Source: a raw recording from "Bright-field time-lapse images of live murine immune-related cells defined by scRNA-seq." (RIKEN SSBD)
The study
The depositors filmed single live mouse cells, then isolated them with an automated cell picker and profiled them by single-cell RNA sequencing, which gave each cell its type. One set covers three cell lines (T cell, leukemia, hematopoietic progenitor), the other primary blood CD4+ T, CD8+ T and B cells.

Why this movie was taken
It is one of many recordings in a collection pairing label-free movies with sequencing-defined cell types; it was not chosen for a particular event. The cell was typed as the leukemia line; the file name suggests the three lines were imaged as a mixture. Greyscale bright field, one focal plane, Nikon Ti2-E, 20x objective. There is no reporter: brightness is optical contrast and depends on focus. 30 frames, 1 min apart, 0 to 29 min. The field is a 32 x 32 µm crop, apparently re-centred on the cell in each frame (inferred), so travel across the dish cannot be read. Any other cell in view is of unknown type. Frames were enlarged 4x (0.08 µm per pixel as shown) with fixed contrast; none were dropped or averaged. No treatment, stimulus or control is recorded; medium, temperature and substrate are unknown.

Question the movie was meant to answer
What do the shape, outline and internal texture of this cell look like over 29 min, and do they change?

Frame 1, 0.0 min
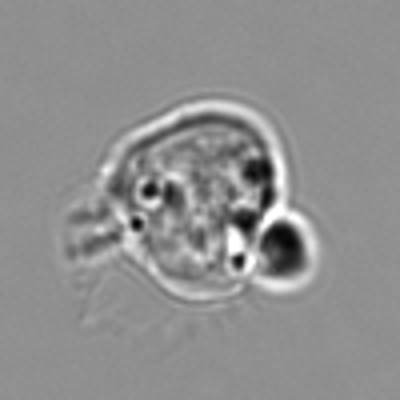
This is a single mouse leukemia cell, a blood-lineage cell that normally lives in suspension or only loosely attached. Its shape reflects a balance between the contractile actin-myosin cortex under the membrane, internal pressure, and any grip on the substrate. The nucleus fills much of such cells, while vesicles, lysosomes and lipid droplets crowd the remaining cytoplasm. The recording asks how outline and internal texture behave over 29 min without labels or a recorded stimulus. Contrast here comes from refractive index and focus, so organelles cannot be named with certainty.

At the start the cell is about 14 µm across and not a simple sphere. Its cortex is smooth and continuous over most of the outline, but one flank sends out a blurred, finger-like projection, probably lying out of the focal plane. Faint threads fan out beyond the neighbouring margin, suggesting filopodia or retraction fibres and therefore some attachment. Inside, the cytoplasm is coarsely granular, with compact, high-contrast bodies gathered near the periphery, probably vacuoles, lysosomes or lipid droplets. A dense round body about 4–5 µm wide abuts the flank opposite the projection; it could be a uropod, the knob that polarised leukocytes carry at their rear, but also a bleb, an apoptotic fragment or separate debris. The intact outline is compatible with a living cell, but one frame cannot establish its health.

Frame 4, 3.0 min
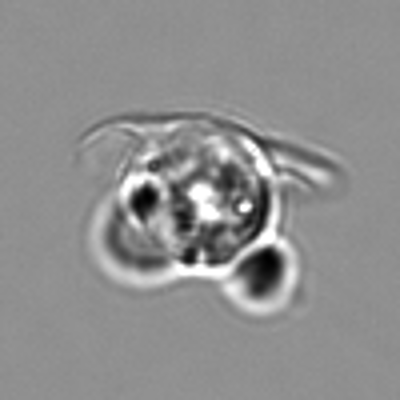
The cell is alive and actively remodelling its surface, replacing its protrusions within a minute or so. A broad, thin membrane veil spreads from one flank at 1 min and is gone from there by 2 min, when a narrow fold and fainter sheets appear along an adjacent margin. By 3 min thin sheets extend from both shoulders facing away from the dense round body, and a smooth lobe about 7 µm wide bulges from another flank. The thin sheets look like ruffles or lamellipodia, probably built by branched actin polymerisation and then folded back. The rounded lobe could instead be a bleb, where pressure pushes out weakly anchored membrane.

The main body now looks more compact and its interior coarser, perhaps through contraction, although rolling or a focus shift could produce the same look. The round body stays attached throughout, making drifting debris unlikely. At 1 min it resolves into several separate inclusions inside one rim, so it is probably a vesicle-filled membrane compartment rather than a solid particle. At 2 min a faint, straight streak trails from its outer side, directed away from the cell, and a weaker trace remains at 3 min. This looks like a thin membrane tether or retraction fibre, which favours a uropod-like knob over an adherent fragment or bleb. The early threads elsewhere are not retained, so they give little evidence of stable adhesion.

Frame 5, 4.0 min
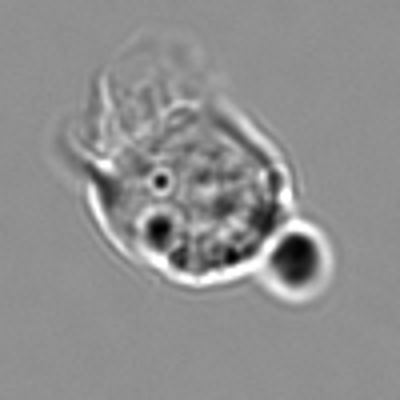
The cell has moved its protrusive activity mostly to one side and spread again within a minute. The two separate shoulder sheets have given way to a broad, thin veil reaching roughly 6 µm beyond the granular body. Its wrinkles and nearly organelle-free interior suggest an actin-rich, ruffling lamella, probably driven by branched polymerisation, rather than a smooth pressure-driven bleb. The lower lobe no longer stands apart: the opposite margin is now one taut, convex arc, so the lobe was either retracted or absorbed as the body widened.

The coarse granules crowd that quiet margin, and the round body remains attached there. This gives the cell a front-rear asymmetry like that of a crawling leukocyte, but one frame does not establish lasting polarity, and re-centring hides migration. The central high-contrast patches have faded, which fits flattening, rolling or a focus shift. Two compact inclusions stay distinct, probably the same vesicles or droplets displaced with the cytoplasm. The earlier compaction was therefore brief.

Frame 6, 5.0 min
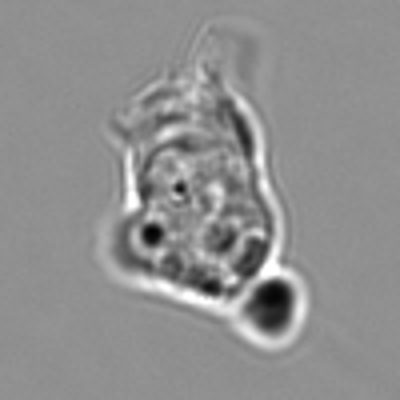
The cell has kept the same front and rear for another minute while lengthening by about 4 µm, which strengthens the case for short-term polarity. Its front half tapers, but the rear, with a newly bulging corner, keeps the body about 15 µm wide across the middle, much as before. The broad veil has been replaced by a thin tongue roughly 5 µm wide, with stacked folds across its base, probably ruffles folding back as actin continues to assemble ahead of them. The rear margin has straightened, which fits cortical actomyosin tension, although no label shows myosin.

The veil, the axis of the two compact inclusions and the rear body have all turned by roughly 20-30° in the same direction, so the cell mostly swung as a unit rather than repolarising. The rear body turned with it and is now pear-shaped, tapering into the cell, and a faint straight streak trails outward from its free side. A soft knob at the rear with a trailing thread is what a uropod with a retraction fibre would look like; a persistent bleb remains possible, and a rigid particle is unlikely. The blurred lobe at the other rear corner may be a bleb or a fold out of focus. Rounded, rimmed compartments now stand out among the rear granules, probably vacuoles brought into focus.

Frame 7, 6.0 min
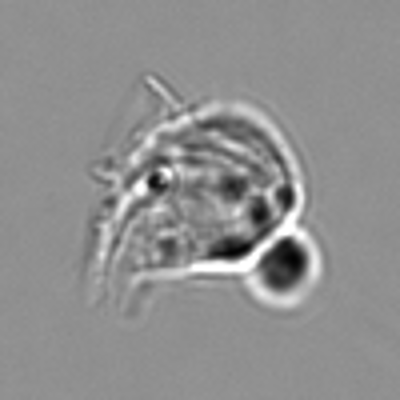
The cell has given up its tongue and reoriented its front within a minute. The former tip is now a smooth, rounded margin with curved ridges beneath it, probably folded membrane and cortex left as the tongue collapsed. Thin sheets and small ruffles now line the adjacent flank and trail past the rear corner that carried the blurred lobe. A straight spike about 3 µm long stands out from this flank, perhaps a filopodium or a sheet seen edge-on.

The protrusive side has swung by about 90°, while the round knob has shifted only about 15° around the body. Rolling as a unit therefore cannot explain it; actin assembly has probably moved to a new stretch of cortex. The exact front was therefore brief, but most of the new sheets still lie in the half of the cell facing away from the knob, so the coarser front-rear arrangement is not lost. The knob is rounder again, a faint streak is still visible beyond it, and the margin leading to it is straight or slightly hollow, as if under tension. Only one compact inclusion remains clearly recognisable; the other may be out of focus or hidden by the deformation.

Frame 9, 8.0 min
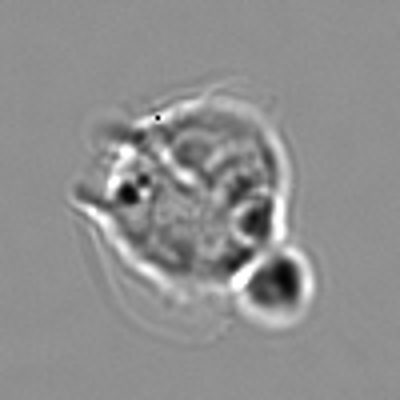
The cell keeps moving its protrusions around the cortex faster than any one front can establish itself. At 7 min it raised a thick, out-of-focus fold about 5 µm beyond the body, with a faint veil around it, almost opposite the knob, while the margin beside the knob was smooth and convex. By 8 min the fold is gone and that shoulder is rounded. A thin veil now reaches about 4 µm out from the formerly smooth margin, right up to the knob's base, so the knob does not always mark a quiet rear.

Two sheets flank a gap beside the compact inclusions. They could be the lips of a macropinocytic cup, but no closure or uptake is visible. The second inclusion is back beside its partner, so it had probably been hidden or out of focus. A rimmed compartment about 3 µm wide stands out near the knob, perhaps a vacuole; focus could explain its appearance. The knob persists, with a sharp boundary at its base, leaving its continuity with the cytoplasm uncertain. At 7 min a straight streak ran outward from it for about 8 µm, again like a tether trailing from a uropod; it is not clear at 8 min, probably because it lies near the edge of focus.

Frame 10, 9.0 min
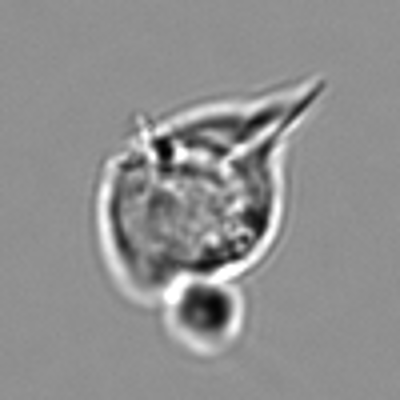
The cell has turned largely as a unit while gathering its surface into one pointed protrusion, which now reaches about 6 µm beyond the body. Its broad base and the ridges running back over the cell suggest a folded, actin-rich sheet drawn to a tip rather than a single filopodium. The knob has swung about 40° around the body, and a compact dark structure, probably one or both earlier inclusions, has turned the same way. Allowing for that turn, the spike arises roughly where a faint sheet edge lay a minute ago, so it may be that sheet extended or folded.

The broad veil has gone, leaving a smooth convex margin. The gap between the two sheets is now at most a small ruffled notch; collapse is as plausible as macropinocytic closure. Small granules and rimmed vesicles crowd the margin near the knob, while the larger compartment is no longer distinct, perhaps through a change of focus. The knob's retained attachment through this turn again argues against loose debris.

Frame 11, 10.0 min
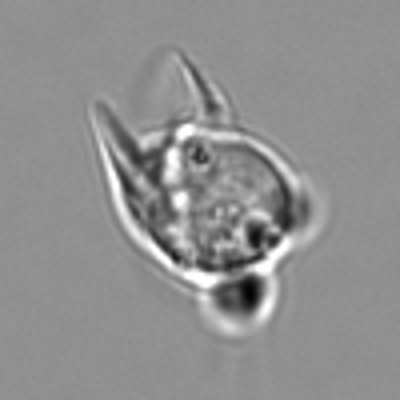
The cell has abandoned its single spike and raised a new pair of pointed projections on a different stretch of cortex, each reaching roughly 5-7 µm out. The protrusive side has swung by at least 60° while the knob has shifted only about 10°, so this is new assembly rather than another turn of the whole cell. A faint film curves from the taller point toward the other, suggesting that both are thickened or edge-on margins of one thin, actin-rich sheet. Such a sheet could be an open, cup-like ruffle, but no closure or uptake is visible.

The spike's former site is now smooth and convex, and a low, blurred bulge nearer the knob may be a small bleb. The knob has flattened against the body into a dome, which supports a soft, deformable structure over a rigid particle. Two dark inclusions, one about 2 µm wide with a distinct rim, now lie just inside its base, perhaps vacuoles or droplets brought into focus.

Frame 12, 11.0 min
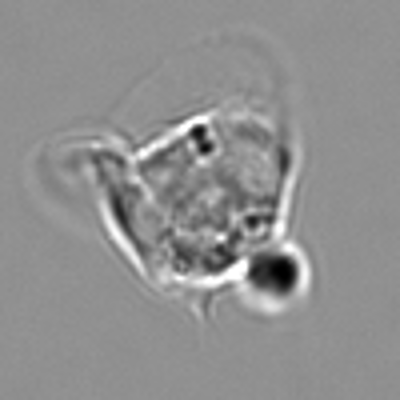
The cell has kept protruding from broadly the same side but has exchanged its points for thin sheets. A nearly organelle-free veil about 14 µm wide now reaches roughly 6-7 µm beyond the granular body, and a second, rounded, blurred lobe fans out from the corner near the former shorter point. This supports reading the points as edges of a sheet, which has probably unfolded or flattened into focus while actin assembly extended it; rapid replacement by new lamellae remains possible.

The granular body has become angular. Its straightened borders, including one between the sheets, suggest cortical tension between protruding corners. Short threads trail from the margin opposite the veil, perhaps retraction fibres, which hints at local attachment.

The knob has shifted about 20° and rounded up again, so its flattening was reversible. The compact inclusions now resolve as a pair just inside the veil's base, while the rimmed one near the knob looks smaller, perhaps through focus. The low bulge nearby is gone.

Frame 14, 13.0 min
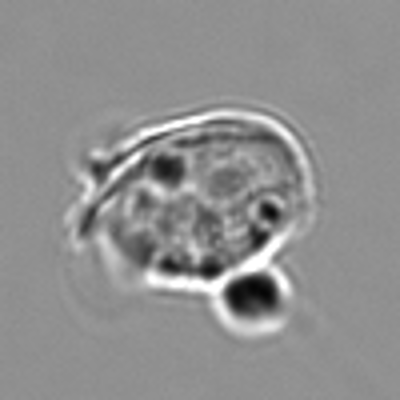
The cell has withdrawn its broad veil and folded that stretch of surface back against the body, so the angular outline has become a rounded oval. By 12 min the sheet is reduced to a curved ridge with a clear gap beneath it. By 13 min that gap has narrowed and the margin is a smooth dome with only a thin internal fold. Loss of actin support plus cortical contraction would explain this. Fluid could have been trapped under the fold, but no closed vesicle can be followed.

Protrusion continues at the end away from the dome, where stacked ruffles persist and a faint new veil appears beside them. The retraction threads are gone, but the streak trailing from the knob stands out most clearly here, running at least 5 µm outward at 12 min and fainter but longer at 13 min. It is probably a membrane tether or retraction fibre, as expected behind a uropod. In neutrophils whose rear cannot contract, membrane at the uropod likewise stays anchored to the substrate and is drawn out [PMC3808352].

The compact pair now appears as one blurred dark body, probably through focus. It and the knob shifted in opposite senses around the cell, so the contents were rearranged rather than simply rotated.

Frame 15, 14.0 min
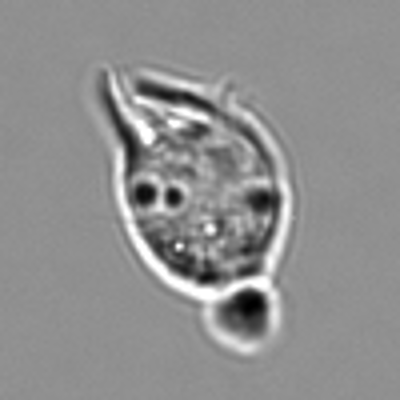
The cell has drawn itself out into a front-rear axis again, with a pointed, folded front almost opposite the knob. The rounded oval is now a teardrop about 18 µm long without the knob. Its front carries a spike reaching roughly 6 µm from its base and a second, thick ridge, with a cleft 2-3 µm wide between their tips. Both are probably sheets seen edge-on, driven by actin assembly. The cleft could be an open, cup-like ruffle, but no closure or uptake is visible.

The front has swung by about 50° and the knob by only about 10°, so protrusion has again been redistributed. The body narrows toward the knob along a straightened flank, which fits rear cortical tension and a uropod-like arrangement. The knob has become tapered. Its trailing streak is not visible in this frame, but a thin, out-of-focus tether could easily be lost for a minute, so its absence here says little about whether the thread persists.

The compact inclusions resolve again as two rimmed bodies, supporting focus as the cause of their merger. They lie about 2 µm farther from the front, suggesting that the cytoplasm shifted or the cell rolled.

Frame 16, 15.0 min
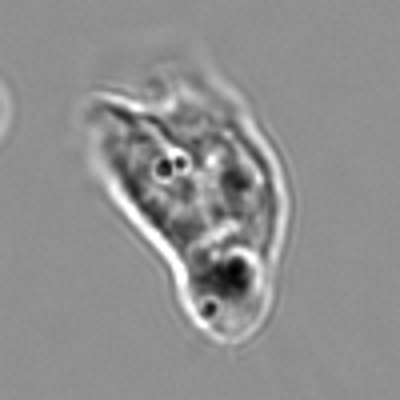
The cell has stretched along its existing front-rear axis and brought the knob inside its outline. The sharp notch at the knob's base is gone, and one continuous margin now encloses a rounded rear lobe about 7 µm wide, joined to the body by a gentle waist. The knob's dark interior lies about 3 µm nearer the body, still partly bordered by a curved rim, and very faint lines trail from the lobe. Cytoplasm has probably flowed through a widened neck, as when a uropod relaxes or broadens, so the knob and body may be one compartment. Alternatively, the rear could have spread over or beneath a separate body, or begun engulfing it. One focal plane cannot separate these.

A rimmed inclusion about 1 µm wide now sits near the lobe's tip; movement or focus could have brought it there. The paired inclusions have shifted about 2 µm frontward and sit closer together, so the contents were rearranged. At the front, the spike has collapsed into a fold running over the body, beside blurred, thin sheets. Protrusion thus persists on this side, probably through continued actin assembly.

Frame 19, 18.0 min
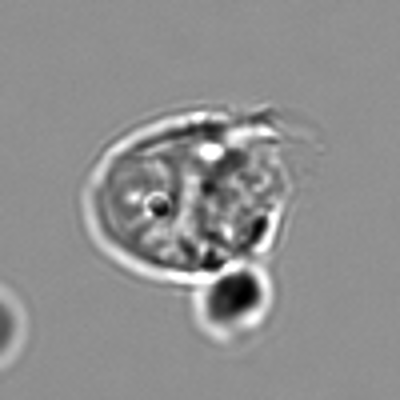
The cell has pulled back from its long axis and re-formed the distinct knob, so the 15-min merging was brief and no engulfment was completed. By 16 min the body had rounded up, probably through cortical contraction, and the knob bulged out again over a broad base into which the body's granules run, with a clear streak about 6 µm long trailing from its tip. By 17 min a sharp border separated them, and it persists at 18 min. The reversible change between an open, granular base and a pinched one suggests a compartment of the cell itself, such as a uropod whose neck widens and constricts. A soft adherent body briefly overlapped by the cell remains possible, because a focal change could hide a boundary.

Protrusion continued elsewhere. A faint veil at 16 min gave way at 17 min to a thick, curved fold reaching about 6 µm out, with a blunt lobe at the opposite end. The cell was then elongated across the knob's axis, so the knob does not dictate the long axis. Now the fold's end is a smooth dome, while small ruffles occupy the opposite shoulder, probably reflecting renewed actin assembly there. The paired inclusions can no longer be followed reliably.

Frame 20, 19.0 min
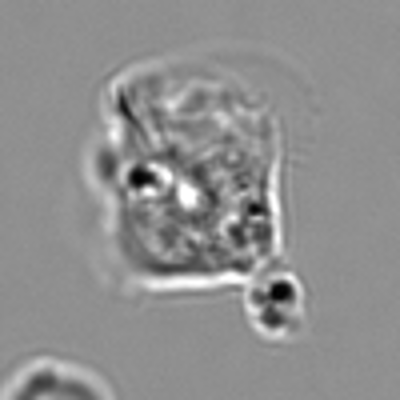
The cell has widened its ruffled shoulder into a broad thin veil and pulled the rest of its body into an almost rectangular shape. The sheet now arches across the whole end opposite the knob, reaching roughly 3-4 µm past the granular cytoplasm, so actin assembly has probably spread along the cortex from the ruffles seen a minute ago. The two margins meeting at the knob have straightened, as expected for cortex under tension between protruding or anchored corners. The former smooth dome is now an uneven flank with converging folds at one corner and a blurred bulge, perhaps a bleb.

The knob has shifted only about 10° but again shows several separate dark inclusions inside a clear rim, as it did at 1 min. Its uniform density is therefore at least partly a focus effect, and a vesicle-filled membrane compartment fits better than a solid particle. In migrating T cells, endo-lysosomes gather in the uropod [PMC13503823], so a uropod would explain the contents and the position opposite the veil; a necked bleb or an attached cell fragment could look alike. A rimmed inclusion near the flank may be the one seen deeper in the cell a minute ago.

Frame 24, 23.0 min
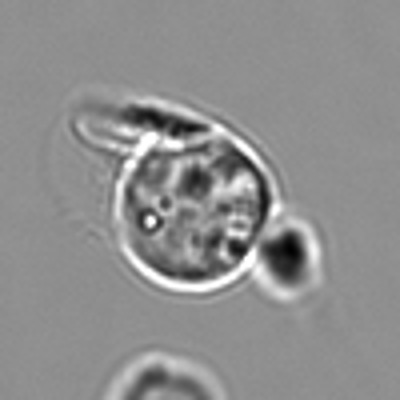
The cell went from spreading to rounding up within two minutes, while its thinnest protrusions stayed largely on the side away from the knob. A small veil there at 20 min widened by 21 min into a fan reaching 4-5 µm beyond the body, probably through renewed actin assembly. By 22 min the body was a taut spindle about 21 µm long, with a swept tail close to the neighbouring cell, though contact cannot be established. It is now a 12 µm disc, as cortical contraction would produce. A thick, folded flap projects at the opposite end from the lost tail, too far around to be explained by the knob's roughly 20° shift. A very faint sheet still surrounds the flank.

The knob looked uniformly dense again at 20 min, flattened against the flank at 22 min and has rounded up since, again behaving as a soft, attached body. The blurred streak trails from its outer side at 22 and 23 min, so the thread stays with the knob while the body changes from fan to spindle to disc, as a tether at the cell's rear would. Two inclusions can be followed from 21 min, probably the earlier pair; their reversing contrast suggests a change in height or focus, not contents.

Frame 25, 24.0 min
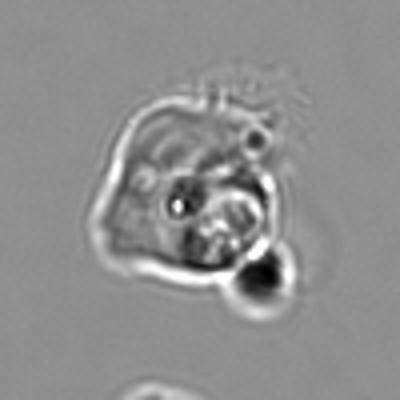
The cell has reversed its rounding within a minute, flattening from a 12 µm disc into an angular body about 15 µm across. A smooth, organelle-poor apron now occupies the side of the former flap. Its curved ridges suggest that the flap unfolded or was drawn back over the body, probably with actin assembly widening the sheet. The coarse granules crowd toward the knob, as if the thin region excluded them, and a curved border about 4-5 µm across encloses some of them. This could be a membrane fold or a large vacuole.

Fine threads and a faint ruffled fringe reach about 3 µm beyond the neighbouring margin, perhaps filopodia or retraction fibres, which hints at local attachment. A second, blurred sheet borders the flank right beside the knob, so protrusion is not confined to the side facing away from it. A rimmed body about 2 µm wide sits at the fringed margin, possibly a small bleb or vesicle, with no visible origin. The knob has shifted only about 20° and stays dense and sharply bordered, so the spreading did not absorb it. The bright inclusion persists, now deeper in the cell.

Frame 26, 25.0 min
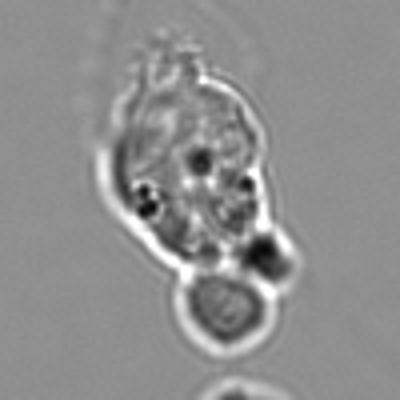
The cell has lengthened into a front-rear arrangement, with ruffles at one end and a large, smooth lobe beside the knob at the other. The lobe is about 7 µm across, appeared within a minute and holds few granules. This fits a pressure-driven bleb at the contracting rear, in which membrane lifts from the cortex and cytosol flows in ahead of the organelles. The sharp border at its base could be remaining cortex, but also two separate surfaces in contact, so a small cell or fragment that drifted in remains possible.

The organelle-poor apron has gone, and granules now spread through most of the body. At the far end, a ragged fringe reaches about 3–4 µm out, probably actin-rich ruffles or filopodia, and a much fainter, broader veil extends beyond it on both sides. The fringe has shifted by roughly 30–40° while the knob has barely moved, so protrusion was again redistributed. The knob looks squeezed and elongated beside the lobe, consistent with a soft body, and a faint streak still runs outward from its side. Two dark inclusions lie side by side near one flank, probably the earlier pair at another focal height.

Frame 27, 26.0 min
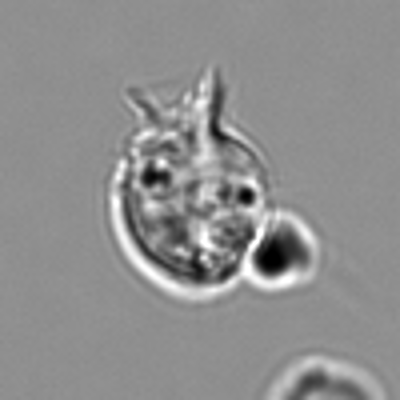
The cell has rounded up again, probably through cortical contraction, while keeping its protrusions on the side that carried the ruffled fringe. Its body is now a granular disc about 12–13 µm across. The fringe has been replaced by two pointed projections, about 5 and 3.5 µm long, with a faint film stretched between their tips. As at 10 min, they look like edge-on or folded margins of one actin-rich sheet, possibly an open cup, but no closure or uptake is visible.

The smooth lobe has gone within the minute. Relative to the knob and inclusions, the rear margin has moved about 2 µm outward into its place and is packed with granules, as expected if a bleb were drawn back under rebuilt cortex. A small neighbour drifting away remains possible, since the other cell has also changed position.

The knob has recovered from its squeezing but is drawn out toward its free side, where the trailing streak leaves it. This fits a soft, tethered rear under tension. The paired inclusions have blurred together and shifted toward the protruding side.

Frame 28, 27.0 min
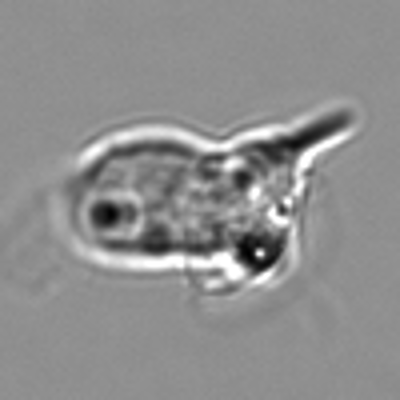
The cell has stretched again within a minute, from a 12–13 µm disc into a two-lobed body about 18 µm long, with a shallow waist on one side. Cortical contraction at the waist could push cytoplasm into the smoother end, while actin assembly reshapes the other. The paired points and film have given way to one thick rod about 5 µm long, perhaps a sheet rolled up or seen edge-on. It lies roughly 50° nearer the knob, and a faint, blurred sheet has appeared off the opposite, smoother end, so protrusion is now divided between the two ends. The paired inclusions, probably the two now sharing one halo, moved into the far lobe, against the sense of the rod's shift. The cell therefore deformed rather than turned as a unit.

The knob hardly shifted around the body, but its dense core now lies within or beneath the cell's margin, as at 15 min. Thin, curved sheets surround it, with short blurred lines beyond them. A uropod broadening into the body would fit; a ruffle cupping an adherent fragment or simple overlap fits too, and uptake is not established. The bright point inside may be an inclusion or a focus effect.

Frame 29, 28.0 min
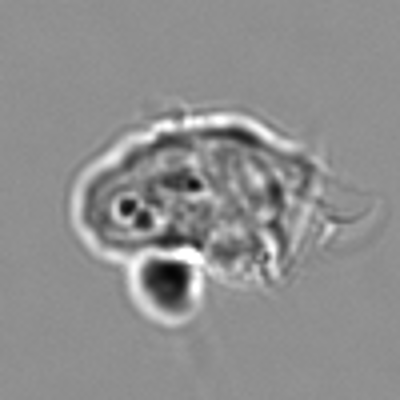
The cell has broadened its protrusive end and the knob stands clear of its margin again, so the apparent cupping at 27 min did not lead to completed uptake. The rod has gone, probably retracted or unfolded. In its place are curved ridges and folds across the front, with a faint film reaching about 4–5 µm beyond it, consistent with actin-driven ruffling and spreading. The waist has filled out into a convex margin, leaving a body about 19 µm long.

The knob now lies outside the margin, round and dense, about 8 µm closer to the smoother end along the cell's long axis. The paired inclusions, distinct again, have shifted only about 2 µm, so turning of the whole cell cannot explain this. The streak again trails from the knob's outer side, so it moved together with its thread. The body may have advanced past a tethered rear, with membrane flowing around the neck. An adherent fragment carried along the surface, or rolling, would look similar, and re-centring hides which part actually travelled across the dish. A bleb fixed to one patch of cortex fits least well.

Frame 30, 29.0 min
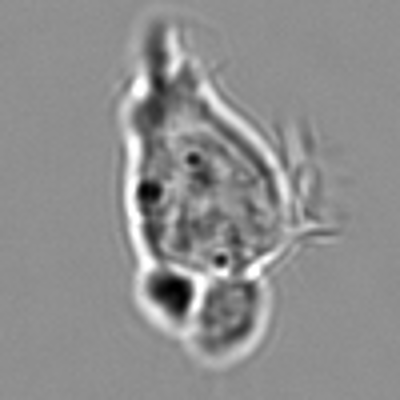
The cell ends the recording by redrawing its long axis rather than turning as a unit. A thick, folded projection about 5 µm long now rises nearly opposite the knob, while a faint, striated sheet and a thin spike remain on the previously ruffled side. Actin assembly probably supports both sites, so protrusion has split rather than simply moved. The straightened flank beside the paired inclusions fits cortical tension.

A granular lobe about 6 µm wide now sits beside the knob, separated from the body by a sharp border. It recalls the 25-min lobe, though on the knob's other side, and could be a bleb into which organelles have flowed. A rounded, textured patch already overlapped the body here at 28 min, so a separate fragment being uncovered is also possible. The knob is squeezed again, consistent with softness. Its persistence, vesicle-like contents and recurring trailing streak make a uropod the likeliest reading, although no label confirms it.

Over 29 min the outline changed repeatedly within single minutes and organelles rearranged, without division or clear uptake. No one front lasted, but the thin protrusions stayed mostly, though not always, in the half of the cell facing away from the knob, so a loose front-rear bias persisted.

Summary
This leukemia-line cell continually remodels its surface without settling on one front, while keeping a loose rear. Actin assembly probably pushes out thin sheets and folds, while cortical actomyosin contraction rounds the body, straightens its flanks and drives occasional blebs. No label tests these roles.

A veil came and went by 2 min. A front-rear axis at 4-5 min was redrawn by 6 min, when protrusion shifted about 90° while the knob barely moved. Paired points at 10 min became a broad veil at 11 min, and that sheet had folded back by 13 min. The cell became a teardrop at 14 min, a roughly 21 µm spindle at 22 min, a 12 µm disc at 23 min and an angular, spread body at 24 min. It ended elongated, protruding at two sites.

The dense, soft knob stayed attached throughout, and a faint streak trailed outward from it in many frames (clearest at 7, 12-13, 16, 22-23, 26 and 28 min). It is probably a uropod, the leukocyte rear, with a membrane tether. Most thin protrusion (about 80% by area) lay in the half of the cell facing away from it, although veils reached or flanked it at 8, 24 and 27 min. The knob merged with the cell's outline at 15 and 27 min, then stood out again.

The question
The movie answers this partly. It is clear on outline: the cell alternates between rounded, angular, teardrop and spindle shapes, often within a minute (compare 0, 14, 22-24 and 29 min), with sheets, folds, spikes and lobes appearing on changing sides (8, 10-11, 26-29 min). There is no trend toward a single shape, and no division.

Texture is less certain. The interior stays coarsely granular with compact inclusions, sometimes excluded from a smooth region (24 min). Inclusions move, merge and change contrast, but one focal plane cannot separate rearrangement from focus or rolling. Migration cannot be measured in the re-centred crop. What appears to be one neighbour passed toward the knob's side by roughly 30-40 µm between 15 and 26 min, as expected if this cell crawled away with the knob trailing, but the neighbour may itself have moved. One cell cannot show what is typical of the line.

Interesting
1. The knob, about 5 µm wide, contains separate inclusions (1, 19 min), deforms reversibly (10, 22, 25, 29 min), opens onto the granular body (16 min) and trails a streak. Another cell of this line in the collection carries a similar granular knob on a neck, with the same kind of trailing streak and ruffles mostly at the other end. Together these favour a uropod; some human leukemia (CLL) cells also polarise spontaneously, with a uropod at the rear [PMC7010256]. An adherent fragment or necked bleb remains possible, particularly because the knob shifted about 8 µm along the cell between 27 and 28 min. Confidence is high that it is soft and attached, moderate that it is a uropod. Membrane dye and a uropod marker such as CD44 or PSGL-1, with z-stacks, would test continuity and identity.

2. Paired ridges with a gap or film between them recur (8, 10, 14, 26 min). They could be open macropinocytic cups or simply ruffles seen edge-on. Confidence in uptake is low, since no closure was seen. Fluorescent dextran with a live actin probe, with and without a macropinocytosis inhibitor, would test it.

3. Lobes with sharp bases appear beside the knob at 25 and 29 min, smooth first and granular later, on opposite sides of it. They may be blebs at the contracting rear, or separate fragments. Confidence is low. Membrane and actin imaging with myosin inhibition would distinguish these.

